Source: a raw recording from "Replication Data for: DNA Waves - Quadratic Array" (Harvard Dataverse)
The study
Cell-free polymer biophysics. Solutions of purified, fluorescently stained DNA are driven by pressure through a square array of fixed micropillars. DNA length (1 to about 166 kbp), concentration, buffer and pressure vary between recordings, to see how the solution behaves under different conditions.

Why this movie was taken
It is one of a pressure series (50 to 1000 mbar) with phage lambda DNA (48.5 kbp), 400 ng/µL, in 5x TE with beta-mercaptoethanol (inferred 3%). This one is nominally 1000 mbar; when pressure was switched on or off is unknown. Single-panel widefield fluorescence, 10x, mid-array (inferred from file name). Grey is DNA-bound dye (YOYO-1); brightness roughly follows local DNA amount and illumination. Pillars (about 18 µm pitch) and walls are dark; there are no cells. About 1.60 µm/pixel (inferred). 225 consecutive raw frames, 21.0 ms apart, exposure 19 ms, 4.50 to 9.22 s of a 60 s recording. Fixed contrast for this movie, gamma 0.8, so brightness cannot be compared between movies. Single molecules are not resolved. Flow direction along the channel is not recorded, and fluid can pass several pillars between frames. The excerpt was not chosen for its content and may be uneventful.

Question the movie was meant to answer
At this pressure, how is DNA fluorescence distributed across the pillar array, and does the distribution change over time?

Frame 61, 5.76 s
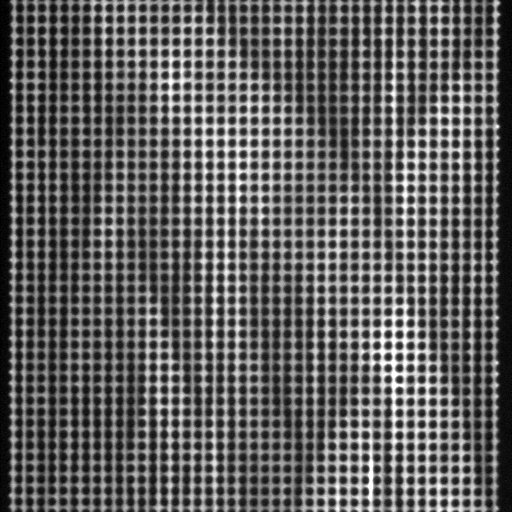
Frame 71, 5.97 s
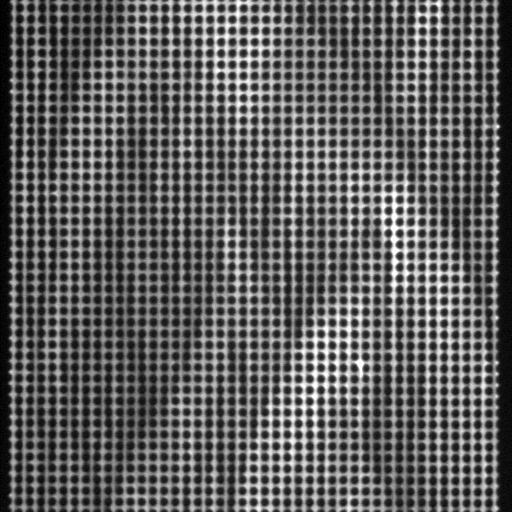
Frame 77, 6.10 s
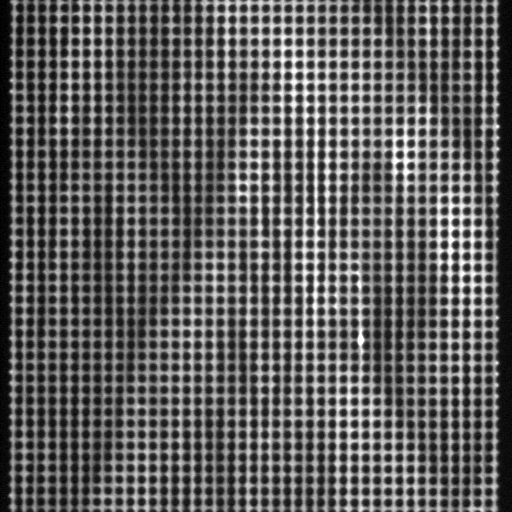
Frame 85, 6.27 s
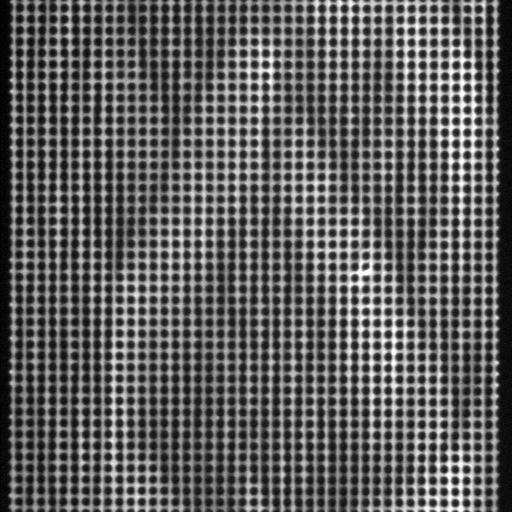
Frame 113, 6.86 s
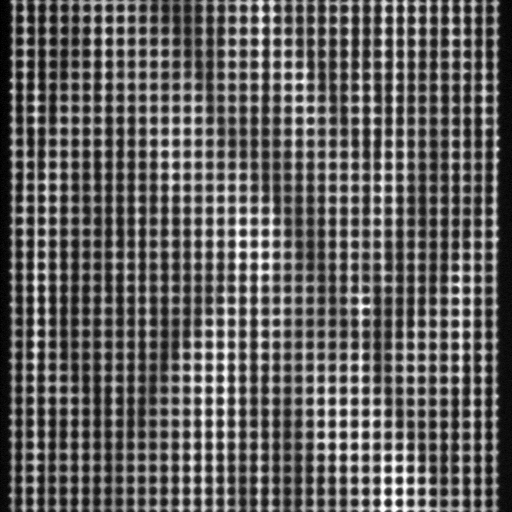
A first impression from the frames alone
Fluid probably runs several times faster than the DNA pattern, so DNA passes through the bands. Seen in frames: specks, if correctly identified between frames, covered rows at about 3 mm/s (5.76-5.81 s), 4-5 mm/s (6.50-6.56 s) and near 9 mm/s (8.04-8.08 s), while fronts kept to about 0.7-1.4 mm/s. Inference: the bands are not simply carried clumps but a slower wave that DNA enters and leaves, like a traffic jam. The specks also creep and stall, so they are imperfect tracers and only their fast phases bear on fluid speed.

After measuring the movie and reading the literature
Bright specks sometimes outrun slower DNA bands
In DNA solution pushed through a forest of tiny pillars, two bright clumps (and probably a third) shot along open lanes at about 3 to 6 mm/s between stalls while the bright DNA bands mostly drifted at about 1 mm/s, so those clumps were not simply carried by the bands; fluid speed was not measured.

The tests this claim needs, passive tracers or a flow rate at this pressure, cannot be run on these files. The one available substitute came out against it: ordinary fine DNA texture in the lanes moves with the bands (0.84-1.03 mm/s), not with the specks, although that measure also missed the known specks.

What is seen is narrower. Three mobile specks were tracked at 1000 mbar, and all three had steps faster than the whole-field band speed of 1.07 mm/s, securely for two. A and B ran at 3-6 mm/s, then crept or parked. During their first runs each smeared into a line within one 19 ms exposure, and in 8 of 9 frames the line's length agreed with the frame step within 1 mm/s, so mis-linking is unlikely there. It is not so clean elsewhere: in B's second run 0 of 5 lengths agree, and C's 8.5 mm/s rests on a faint linking streak. Local band speed was also higher in those places (up to 3.8 mm/s around B's second run; median 2.6 mm/s at x=40 near C).

The specks do not keep their place in the pattern. Over its path A falls about 300 um behind a point moving with the bands, and B gains about 430 um. Averaged over stalls, A is slower than the bands (0.78 mm/s), so 'faster' applies only to bursts. Stalls do not clearly coincide with bright bands, so the traffic-jam idea is not supported.

The fluid probably does outrun the bands at times, because a passive clump should not exceed local fluid speed. At 150 mbar one speck ran steadily at 0.56 mm/s; proportional scaling would give 3.7 mm/s at 1000 mbar, but this is one speck and an assumption. That speck also beat its own bands (0.25-0.41 mm/s), so part of the effect is probably ordinary lane-centre flow compared with a depth-averaged signal. No other movie shows stop-and-go specks (0 of 4). The frames are consecutive and unaveraged, so processing did not create the bursts.

That DNA molecules pass through the bands, and why, is untested. The source paper could not be opened. The nearest opened paper, PMC10603618, describes accumulation and washing of DNA at pillars, mean velocities up to about 10 mm/s in a triangular array, and a need for particle tracking during wave passage. What is left as new is a two-speck hint towards that measurement.

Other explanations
1. Different objects mis-linked: about 5% for the first runs of A and B (8 of 9 streak lengths agree); about 25% for C; B's second run fails the length test (0 of 5) in speed, though its track is continuous.
2. Lane-centre flow against a depth- and area-averaged DNA signal, with no special wave property: about 40% that this explains most of the gap. For: the 150 mbar speck (0.56 mm/s) already beats the bands there (local 0.25-0.32, whole-field 0.41), a factor 1.4-2. Against: the bursts of A and B are 3-6 times band speed.
3. Bands are carried clumps and large aggregates are unrepresentative: about 25%. For: fine DNA texture moves with the bands; A's net speed (0.78) is near band speed. Against: fast specks do cross the pattern.
4. Specks stick to pillars, so stalls and net speeds say nothing about flow: likely (about 80%; sideways shifts while stalled); compatible with the best explanation.
5. Elastic snap-back on release: under 5%; runs of 100-200 px last several frames along the flow.
6. Traffic jam (specks slow in bright bands): not supported. Spearman -0.24, p=0.10 (A) and -0.07, p=0.80 (B); brightness fast vs slow 1.15 vs 1.18 (A), 1.04 vs 1.08 (B).
7. Data handling: frames are consecutive raw frames, so frame averaging or splicing cannot make the bursts here; no repeated frames (frame differences 7.3-9.1). Widefield depth averaging can contribute (rival 2). The 4.7 s excerpt limits the count. Pair-averaging at 100 and 50 mbar would hide short streaks, so absence there is weak.

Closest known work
Nearest opened: PMC10603618 (large parts read), same group, triangular pillars, same DNA concentration. Same: waves with abrupt accumulation of DNA in vortices that entangle and vanish, and mean gap velocity from measured flow rate (up to 8.7-10 mm/s). It says particle tracking velocimetry during wave passage 'will be necessary'. Left as new: only speck tracks and band speeds from one 1000 mbar movie, two specks secure.
PMC10893274 (opened, large parts read): quadratic array with matching pitch; waves, kymographs, blob growth and shedding; says solvent flow still needs to be understood. No tracer speed in passages read.
PMC9611613 (passages read): pillar-array DNA separation, undulating streams at 8.2 mm/s; different sample.
PMC6368571 (abstract only): elastic waves between two obstacles; not DNA bands in an array.

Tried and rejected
Fast component in ordinary DNA fluorescence: only a pattern-speed peak; weak null because the known specks were not recovered by it.
Specks slowing in bright bands: no clear relation.
400 mbar fine texture: near-static component dominates, no tracer speed.
B's 8.6 mm/s step: rejected, diffuse streaks and streak lengths that disagree.
A first multi-movie script returned nothing and was rerun.

